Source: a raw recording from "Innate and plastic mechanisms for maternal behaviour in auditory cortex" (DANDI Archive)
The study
The authors imaged calcium in excitatory or inhibitory neurons of the auditory cortex of female mice during pure tones, recorded pup distress calls and calls morphed in tempo. They ask how much cortical sensitivity to pup calls is innate, and how pup experience and oxytocin shape it.

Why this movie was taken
It is one of many recordings, not chosen for its content. Mouse NV25, a pup-naive virgin female, was imaged at baseline, before co-housing with a mother and litter; the collection also holds later stages. In vivo two-photon imaging of a calcium indicator (name not recorded) in inhibitory neurons; a cell brightens as calcium rises with firing. Prototypical pup calls (the most common interval between syllables) were played; the session label lists 51f, p26 and js1. Sound times are not stored, so changes cannot be tied to a call. One grey panel, 232 frames about 0.26 s apart, 0 to 59.14 s, an excerpt (raw frames 852-1085 of 1220). Running mean of 3 frames (0.8 s), light smoothing, fixed contrast, enlarged 1.5-fold; no correction for motion or bleaching. Scale not recorded; the picture may be rotated or mirrored.

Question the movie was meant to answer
Do inhibitory neurons in a naive female's auditory cortex change in calcium while prototypical pup calls are played, and if so which cells and when?

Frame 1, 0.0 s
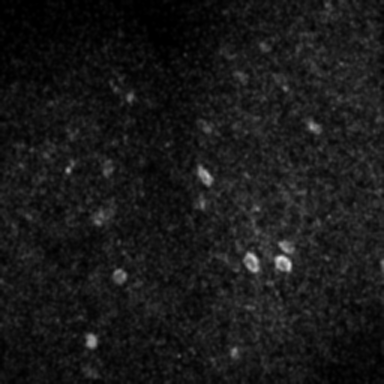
Inhibitory interneurons of the auditory cortex are being filmed through a calcium indicator. These GABA-releasing cells are a minority, in other cortical work roughly a fifth or less of neurons, and they restrain and time the firing of excitatory neighbours. Sound-driven input from thalamus and local excitatory cells depolarises them, spikes open voltage-gated calcium channels, and the indicator brightens within a fraction of a second, then fades over about a second as calcium is pumped out. The experiment asks whether pup calls recruit these cells before the female has lived with pups, since inhibition that later adjusts could help make calls salient.

At this moment a sparse set of somata, perhaps fifteen, stands out from faint, grainy neuropil. Two neighbouring cells are brightest, each a ring around a dark centre, as expected when indicator fills cytoplasm but not the nucleus; a dimmer cell abuts one of them. A rounder cell has a weaker rim, and another is filled throughout, perhaps cut above its nucleus or with indicator inside it. A darker swath probably lies under a vessel. Brightness in one frame mixes expression, focal depth and calcium, so the brightest cells are not necessarily the most active; only changes from here will show that.

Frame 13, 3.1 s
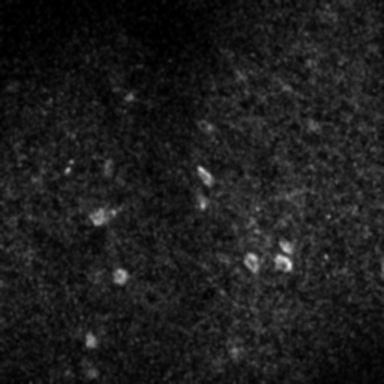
No interneuron shows a clear firing transient here; the cells seem mostly to have been sampled at a slightly different depth, probably as brain pulsation or small movements of the mouse shifted the tissue along the optical axis. Cells change in opposite directions and alter their outlines while staying in place. An irregular soma on the side of the dark swath away from the bright pair gains signal, mostly after 2 s, and a short process, probably a proximal dendrite, comes into view beside it. The round cell brightens and its dark nucleus becomes clearer, whereas one of the bright pair and the filled cell dim, and faint fibres appear in the neuropil.

Calcium entering a cell would brighten it without redrawing its shape. The irregular and round cells could still be responding to a call, but their slow rise, without a sharp onset, cannot be separated from refocusing. One soma near the far edge fades within 0.5 s, which could be calcium falling after earlier spikes or the same shift in depth.

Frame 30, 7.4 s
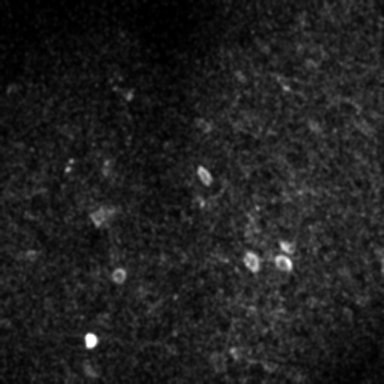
One interneuron has probably fired a strong train of spikes, the first convincing calcium response in this excerpt. The compact, evenly filled soma beyond the round cell nearly doubles in brightness by 4.4 s, slips back at 5.1 to 5.4 s, then climbs steeply until parts of it reach the display ceiling from 6.7 s and more of it by 7.4 s, hiding its true peak. The climb over more than a second suggests that calcium from successive spikes is adding up faster than pumps and buffers can clear it.

Refocusing alone is a poor explanation for the climb: this cell brightens about threefold without moving, while the soma just beyond it shows no matching rise. The smaller early step is less secure, because the irregular soma and the round cell are also brightest near 4 s, then fade together as their outlines change, which supports the earlier reading that their gain was largely a shift in depth. The irregular soma stays dim during the climb. The round cell instead recovers between 6 and 7 s, then slips again; a few spikes could explain this, but so could its changing ring. The bright pair shows no comparable surge.

Strong activation is therefore confined to one cell among those visible. A pup call could have driven it, but so could spontaneous activity or a change in arousal.

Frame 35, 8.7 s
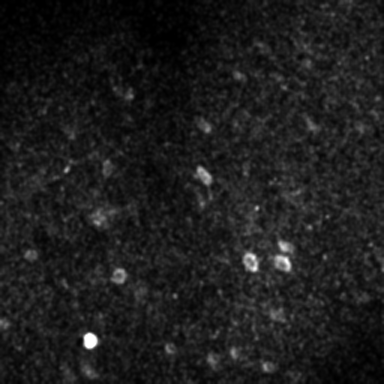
The strongly active interneuron keeps its calcium high: its compact soma stays at the display ceiling for the whole interval, with no visible decay. A brief burst would probably have begun to fade by now, so spikes are probably still arriving, although a peak far above the ceiling could hide an early decline. Its profile becomes slightly rounder, so a change in depth may add to the signal.

Around it, the tissue has shifted in depth again. From 7.7 to 8.2 s several small somata emerge near the edge beyond the bright pair, and point-like spots, probably processes cut across, appear beside the pair. The spindle-shaped cell by the dark swath loses its hollow centre and shows a short process, while the irregular soma blurs. These simultaneous changes of outline argue against a shared calcium response. The pair keeps similar brightness, so no spread of strong activation from the one active cell is visible.

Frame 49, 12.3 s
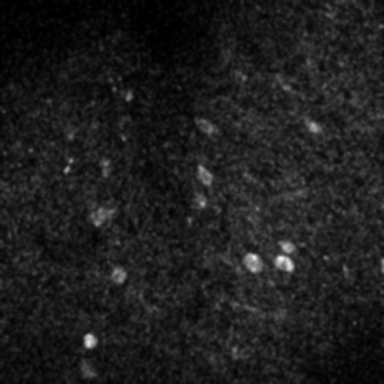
The strongly active interneuron is probably ending its train of spikes, letting pumps and buffers bring its calcium down. Its soma stays at the display ceiling through 11.0 s, more than three seconds after first reaching it, then falls below it by 11.8 s and further by 12.3 s, showing uneven internal texture again. The true decay may have begun earlier, hidden by saturation.

The focal plane also moves as the cell fades, so the fall cannot be read as calcium alone. The bright pair and the round cell lose their dark nuclei, small somata near the edge vanish and fine fibres appear. A briefer, partial blurring of the rings at 10.0 s left the active cell saturated, which modestly favours a real calcium fall.

One soma on the far side of the dark swath brightens between 11.8 and 12.3 s. It could be starting a response, but its outline changes during the same shift, so this remains unconfirmed.

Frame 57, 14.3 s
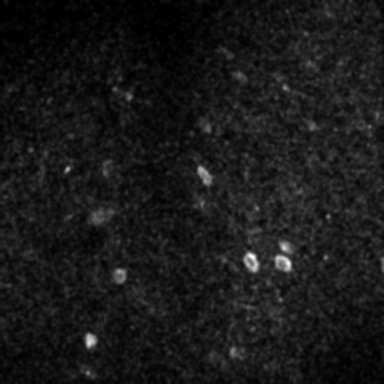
The strongly active interneuron probably receives a short further burst of spikes, and the rest of the field is steady enough to show it. Its soma falls to about half its plateau by 13.1 s, rises again by roughly half to a peak at 13.8 s, then dims and becomes wedge-shaped by 14.3 s. By 13.1 s the bright pair regain dark nuclei inside bright rims, the round cell and the spindle-shaped cell become clearer rings too, and the small fibres in the neuropil fade, so the tissue has mostly returned toward its earlier depth. The pair and the spindle-shaped cell then keep similar outlines while the active cell rises and falls. A small soma below the pair about doubles in step with it, peaking near 13.6 s and fading by 14.3 s, so both cells may have shared a brief input; its faintness keeps this tentative.

The soma on the far side of the dark swath that brightened at the end of the last interval peaks at 12.5 to 12.8 s, about three times its earlier level, and fades smoothly back over about 1.5 s. That quick rise and slower fall resemble calcium entering during a short burst and then being cleared. Another cell nearer the swath loses its outline early but fades less and not in step. A brief response is therefore at least as likely as refocusing, although the rise came during a depth shift.

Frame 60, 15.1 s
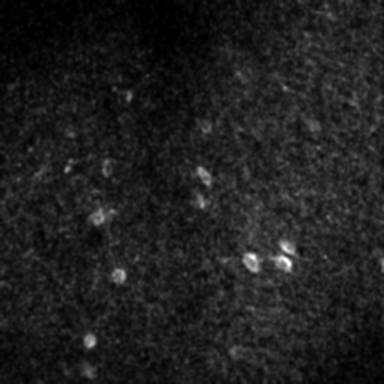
The tissue is moving along the optical axis again, and no interneuron shows a clear new calcium response. The cell abutting one of the bright pair changes from a partly filled profile into a larger ring with a dark nucleus, so the plane now cuts it nearer its middle. Its neighbour in the pair loses part of its rim and shows a short, tapering process pointing toward the other member, probably a proximal dendrite. A small soma emerges beside the spindle-shaped cell, and the irregular soma sharpens with a spot at its side, much as it did around 3 s, which suggests a similar depth.

The strongly active interneuron dims gradually and becomes round from 14.3 to 15.1 s. Calcium may be clearing as spiking slows, but its new outline means that depth contributes. The neuropil around the bright pair looks slightly brighter, with fine fibres appearing; activity in local axons and dendrites could add to this, though refocusing is enough to explain it.

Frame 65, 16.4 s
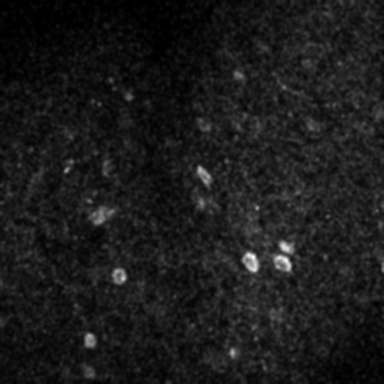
The tissue completes another excursion in depth, and no interneuron shows a clear new calcium response. The small soma beside the spindle-shaped cell brightens to about 15.6 s and fades by 16.4 s, a time course that a brief burst of spikes could produce. However, the irregular soma across the dark swath sharpens and blurs almost in step, briefly showing a thin process running toward the round cell, so a passing change of focal plane explains both more simply.

By 15.9 to 16.4 s the bright pair and the round cell are clear rings again, while the cell abutting the pair loses its dark centre, as expected if its nucleus lies at a different depth.

The strongly active interneuron is now well below its earlier peak, squarer and slightly darker in the middle. Its rise in calcium has probably largely subsided, since it stays dim even as the other cells return to a plane near mid-soma, although its changed outline leaves some contribution from depth.

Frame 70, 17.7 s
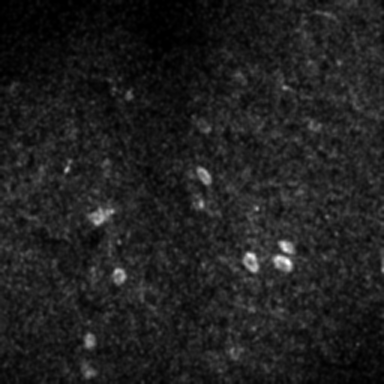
The interneurons again show no clear new calcium response, as the tissue drifts back toward the depth sampled near 15 s. The irregular soma sharpens after 17.2 s, with a bright spot at its side, and the thin process running toward the round cell reappears faintly. Meanwhile the spindle-shaped cell opens into a cleaner oval ring, and the cell abutting the bright pair fills out into a more regular profile. Such coordinated redrawing of outlines points to refocusing, not firing.

This return is informative for one cell. The small soma beside the spindle-shaped cell had tripled in brightness near 15.5 s, but now stays at about half that level although the irregular soma regains its full brightness. A passing change of plane therefore explains the irregular soma well and the small soma less well; it may have fired a brief burst then.

A small soma near the edge, beyond the bright pair, fades from a compact spot at 16.4 s to a faint, broader ring by 17.2 s. Calcium clearance after a few spikes could contribute, but its changed outline favours a different cut through the cell.

The formerly strongly active interneuron stays dim and becomes more oval, with no further rise. Its persistence at this level through another depth change supports the view that its calcium had largely fallen, and that no strong spike train has followed.

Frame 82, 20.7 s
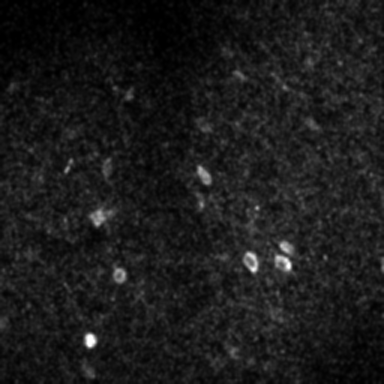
The same interneuron that responded before has very probably fired a second strong train of spikes, again alone among the visible cells. Its compact soma stays dim to about 18.7 s, brightens slightly by 19.2 to 19.7 s, then jumps to the display ceiling by 20.2 s and remains there at 20.7 s. The steep phase takes about half a second, quicker than the first climb, so calcium entry probably outran clearance sooner, perhaps because spiking was denser.

The tissue does change depth meanwhile: the round cell thins into a cleaner ring and the bright pair show larger dark nuclei. None of them surges, however, and the soma just beyond the active cell fades, so refocusing cannot account for the rise.

This second surge, about 13 s after the first, shows that the cell can be recruited repeatedly and strengthens the reading of the first as genuine calcium. Recurring calls could drive it, but two events cannot exclude spontaneous bursts or shifts in arousal.

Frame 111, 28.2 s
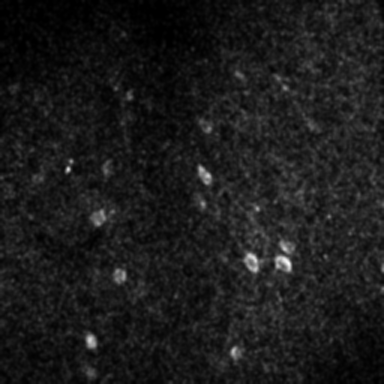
The repeatedly active interneuron lets its second surge subside within about a second, then is very probably driven into a third, longer one. Its soma is textured and well below the display ceiling from 21.5 to 22.0 s, reaches the ceiling again by 22.8 s and stays there to about 26.6 s. It then falls quickly and is at its dimmest near 27.6 s, as expected when spiking slows and pumps clear calcium. The irregular soma also blurs at 22.0 s, so depth may deepen that earlier dip, but the bright pair keep their rings and do not surge with the cell.

A second interneuron probably joins it. A small soma below the bright pair, faint until 22.5 s, doubles by 23.3 s, holds near that level, then jumps to about four times its starting brightness at 26.1 s and loses nearly all of that jump by 27.1 s. So sharp a rise and fall, while the bright pair change little, suits a short burst of spikes, although its outline sharpens into a crescent, so refocusing may contribute. The jump comes as the first cell's plateau is ending, so the two share a period of activity without following the same course. Surges at uneven intervals fit irregular drive or spontaneous bursts, and without sound times neither can be linked to calls.

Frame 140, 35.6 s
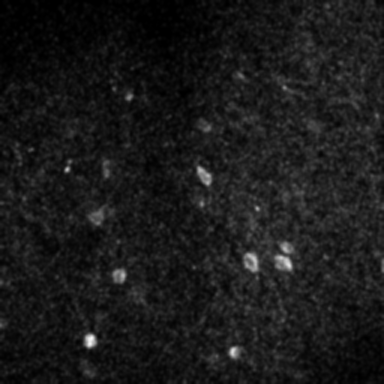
The repeatedly active interneuron very probably fires a fourth strong train in two parts, and the small soma below the bright pair convincingly joins the second part. The first cell climbs from 28.2 s to the display ceiling at 28.7 to 29.2 s, slips at 29.4 to 29.7 s, reaches the ceiling again by 30.0 s and stays there through 35.1 s, then is dimmer and textured by 35.6 s as clearance overtakes calcium entry. The second cell stays faint through the first part. It brightens from 30.2 s, more than triples by 31.5 s, stays very bright to 34.8 s and fades alongside its partner.

The bright pair blur at 29.4 s and recover without surging, so depth may deepen the slip between the two parts but does not explain the sustained rise. This overlap strengthens the earlier suggestion of shared activation, while the first part shows that the active cell can also be driven alone. Common excitatory input or an arousal change could recruit both cells; a call remains only one possible trigger.

The round cell's rim also doubles in brightness between 32.0 and 33.5 s, then dims. It may have fired modestly, but its ring clears and blurs with depth, so this stays tentative.

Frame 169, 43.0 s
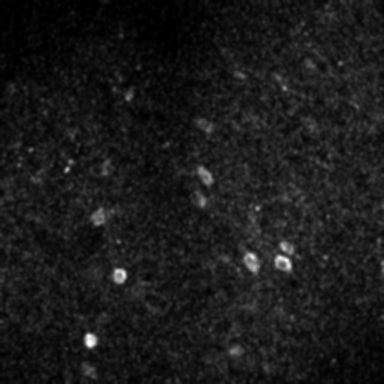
The repeatedly active interneuron very probably fires a fifth train, weaker in onset than the last and without the small soma below the bright pair. Clearance brings the first cell down to a dim, textured profile by 36.6 s. It then doubles within a second to touch the display ceiling at 37.6 s, but wavers just below it until about 39.2 s, as if new spikes only balance clearance. From 39.4 s it builds further, is brightest near 42.0 s, and is clearly declining by 43.0 s. The second cell fades through 36.9 and 38.1 s and stays faint, as expected if its calcium is cleared and no new train follows. The two cells therefore do not always fire together: they may share an intermittent input or differ in threshold, and their earlier overlap could also be partly chance.

The round cell's rim brightens at 39.4 to 40.5 s, dips at 41.7 s and is bright again at 42.5 to 43.0 s. The irregular soma brightens and fades nearly in step around these times, so refocusing probably explains part of this, although a modest calcium rise remains possible. The bright pair shows no surge.

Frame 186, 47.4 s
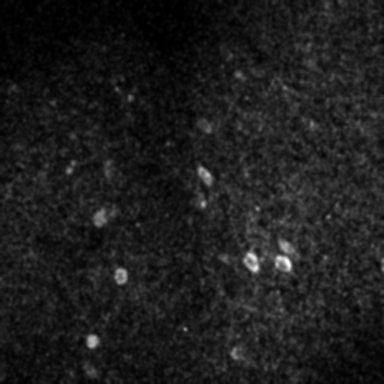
The repeatedly active interneuron lets its fifth train subside after one more short burst, and pumps and buffers then overtake calcium entry. Its soma dims clearly at 43.3 s, climbs back to the display ceiling at 44.0 to 44.5 s, then falls to a dim, textured profile near 47.0 s. The return probably reflects renewed spikes, although the irregular soma also brightens somewhat then, so depth may contribute.

The round cell brightens in step: its rim gains about half from 43.5 to 44.5 s, when it is brighter than at any earlier time, and fades over the next three seconds. The bright pair keep strong, clear rings as it fades, so a general loss of signal cannot explain this. That strengthens the earlier suggestion of a weaker calcium rise in the round cell, perhaps from shared input, although its outline also becomes more oval with refocusing.

The small soma below the bright pair stays faint, merely changing to a crescent, so it again shows no strong train alongside the active cell.

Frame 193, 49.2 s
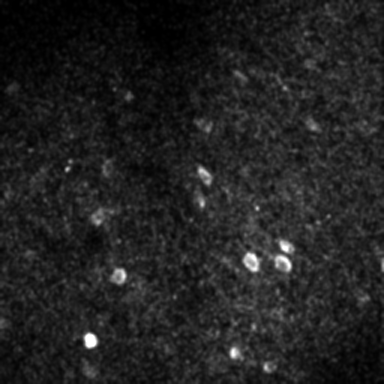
The repeatedly active interneuron very probably fires a sixth strong train soon after the fifth has been cleared to a dim level. Its soma starts to rise at 47.4 s, doubles to the display ceiling by 47.9 s and stays there. A doubling within half a second suggests dense spiking from the start.

The small soma below the bright pair brightens over the same half second and peaks near 48.1 s at about three times its level at 47.4 s. It then loses more than half of that gain by 48.9 s, as expected if a short burst ends, and turns upward again by 49.2 s. This further overlap supports intermittent shared excitation, although the fifth train without it shows the coupling is not fixed, and its early fall while its partner stays saturated shows that the two are not driven identically. The 0.8 s averaging hides which cell leads.

The tissue also changes depth: the irregular soma hollows and dims, and a small soma emerges beyond the second cell. The cell abutting the bright pair brightens mainly from 48.6 s as its profile becomes more compact, so a calcium rise there is only possible. The round cell gains little while its outline changes, so it shows no clear response this time.

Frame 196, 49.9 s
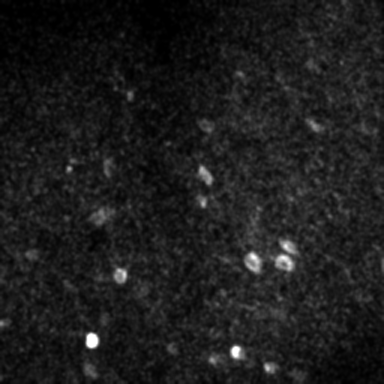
The two co-active interneurons carry high calcium together, the repeatedly active cell through continued spiking and its partner probably through a second burst. The repeatedly active cell stays at the display ceiling throughout. The small soma below the bright pair, which had lost more than half of its first gain, climbs again to its brightest near 49.7 s, with part of its profile at the ceiling, and is only slightly dimmer at 49.9 s. Two peaks about 1.6 s apart, inside one plateau of its partner, fit two volleys of shared input, or one longer drive that the small cell follows less faithfully.

Depth contributes to this second rise, because several faint somata emerge around that cell at the same time, while the irregular soma blurs and the spindle-shaped cell loses its hollow centre. Depth alone does not account for it: a very similar view near 8 s, with the same faint somata present, showed the small cell at only about a quarter of this brightness. The faint somata's joint appearance at both times is better explained by refocusing than by recruitment of a whole group.

The cell abutting the bright pair dims as it changes from a compact profile to a longer oval, which weakens the possible calcium rise suggested for it earlier. The pair and the round cell show no surge.

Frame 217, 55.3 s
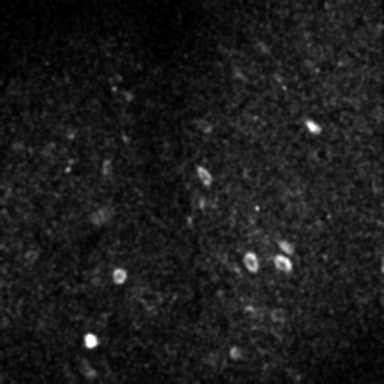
A third interneuron has probably fired a burst. The elongated soma beyond the bright pair, on the side away from the small co-active cell, stays faint with only small flickers through 54.3 s, then brightens nearly fivefold by 55.0 to 55.3 s. That jump within about a second fits rapid calcium entry. The bright pair and the spindle-shaped cell keep similar rings, so a general refocusing does not explain it, though this cell's profile is more compact and depth may add. The same soma tripled near 12.5 s and faded over about 1.5 s, so this may be its second burst in the excerpt and certainly its larger rise. How long its calcium stays high is not yet visible.

The small co-active cell fades from 50.7 s, recovers a little at 53.0 to 53.3 s, and ends as a dim, broad profile, as expected if spiking largely stops and calcium is cleared; its outline changes too. The repeatedly active cell stays at the display ceiling, now for about seven seconds, its longest plateau so far, so it probably keeps firing after its partner stops, although it is starting to fade by 55.3 s.

The round cell's rim nearly doubles from 51.7 to 54.3 s while the active cell is at its brightest, then dims, another tentative sign of weak shared drive. These staggered responses suggest partly independent inputs, rather than one signal recruiting all these cells together.

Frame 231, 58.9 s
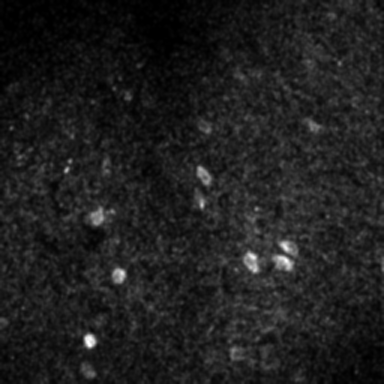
The third interneuron has probably finished a brief burst and is clearing its calcium. Its elongated soma dims steadily from 55.3 s and is faint by 57.1 s, while the bright pair and spindle-shaped cell keep much of their signal. That decline over nearly two seconds supports a short calcium event, though averaging stretches its apparent time course.

The repeatedly active interneuron ends its long plateau after about eight seconds, falling to a textured, mid-level profile by 57.1 to 57.3 s as clearance overtakes entry. It then partly recovers by 58.9 s. Depth changes again as it does so: the irregular soma sharpens, the soma beside the spindle-shaped cell emerges and the cell abutting the pair opens toward a ring, much as near 15 s. Depth may therefore contribute, but in the similar views near 15 and 18 s the active cell was only about half as bright as now, so a few more spikes have probably kept or raised its calcium. The small co-active cell stays faint.

Over the excerpt, strong calcium responses were confined to a few interneurons, mostly one repeatedly active cell. Without sound times, these responses cannot be assigned to pup calls.

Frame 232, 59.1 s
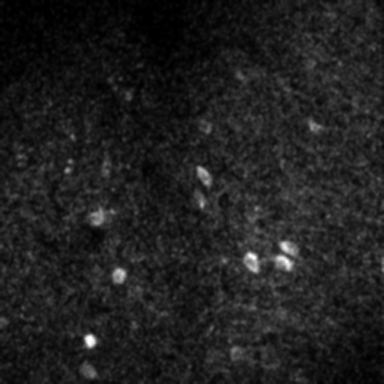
The repeatedly active interneuron does not visibly change as the excerpt ends. The middle of its soma brightens a little and a few more points reach the display ceiling, but the signal of the whole cell stays the same, as expected from a slightly different cut through it. The tissue is still shifting: the irregular soma dims over the same quarter second, the soma beside the spindle-shaped cell fades, the spindle-shaped cell's hollow centre fills and one of the bright pair becomes a smoother ring. The partial recovery described in the last note therefore holds without growing further. Neighbouring frames also share averaged data, so a step this short could not show a new train of spikes even if one had begun.

The small co-active cell and the third interneuron stay near their faint levels, so neither joins it clearly. The recording stops with calcium in the active cell at a middle level, before showing whether it would build into another sustained plateau.

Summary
Inhibitory interneurons restrain and time the firing of neighbouring cortical neurons. When excitatory input makes them spike, calcium enters and the indicator brightens; it dims as pumps and buffers clear the calcium.

Strong responses here were sparse. One compact interneuron very probably fired at least six trains, at the display ceiling from about 6.7 to 11.8, 20.2 to 21.0, 22.8 to 26.9, 28.7 to 35.3 (with a brief slip near 29.5), 39.2 to 43.0 and 47.9 to 56.1 s, with shorter bursts at 13.8 and 44.3 s. A second, small cell below the bright pair probably joined it weakly at 13.6 s and more strongly at 26.1 s, convincingly at 31 to 35 s and again with two peaks at 48.1 and 49.7 s, but not during the fifth train. A third, elongated cell probably fired a short burst near 55 s, and perhaps a smaller one near 12.5 s. The round cell may have responded weakly several times after 33 s, most clearly at 44.5 and 54.3 s. The bright pair never surged. Repeated shifts in tissue depth redrew many outlines, so most smaller changes cannot be read as calcium.

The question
The movie answers the question partly. Some inhibitory neurons in this naive female did change in calcium during a session in which prototypical pup calls were played. The clearest evidence comes from moments when the tissue lay at a similar depth. The views near 15.4 and 49.4 s resemble each other, yet the repeatedly active cell is dim in the first and saturated in the second. The views near 8.2 and 49.7 s also match, yet the small cell is about four times brighter in the second. The third cell peaks at 55.0 to 55.3 s. Most other visible cells show no convincing response. Whether calls caused any of this is not answered, because sound times are missing; spontaneous firing or arousal remain possible.

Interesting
1. The repeatedly active cell's plateaus vary from about one to eight seconds without a steady trend: roughly five, one, four, six or more, four and eight seconds. In another baseline recording of the same field, the same cell also moved between long plateaus and low levels. It may have two preferred levels of firing, or follow slow swings in arousal or network state. I am confident that the durations vary, but unsure why; saturation hides the true peaks. Unsaturated, motion-corrected traces with pupil and running records, across silent and call blocks, would test this.

2. The two co-active cells overlap in some trains and not others, and even when they overlap the small cell can fall while its partner stays high. They may share an intermittent input but differ in threshold or subtype. Confidence is moderate for overlap, low for shared input, since one minute holds few independent events. Trial-by-trial correlations against shuffled times, then paired recordings and post hoc parvalbumin, somatostatin and VIP staining, could separate these.

3. The brightest pair stay bright without surging. They may express much indicator, fire steadily, or be untuned to whatever recruits the others. Confidence is high that no large surge occurs, low for the cause. Targeted electrical recording, a calcium-independent reference label and varied sounds would distinguish them.

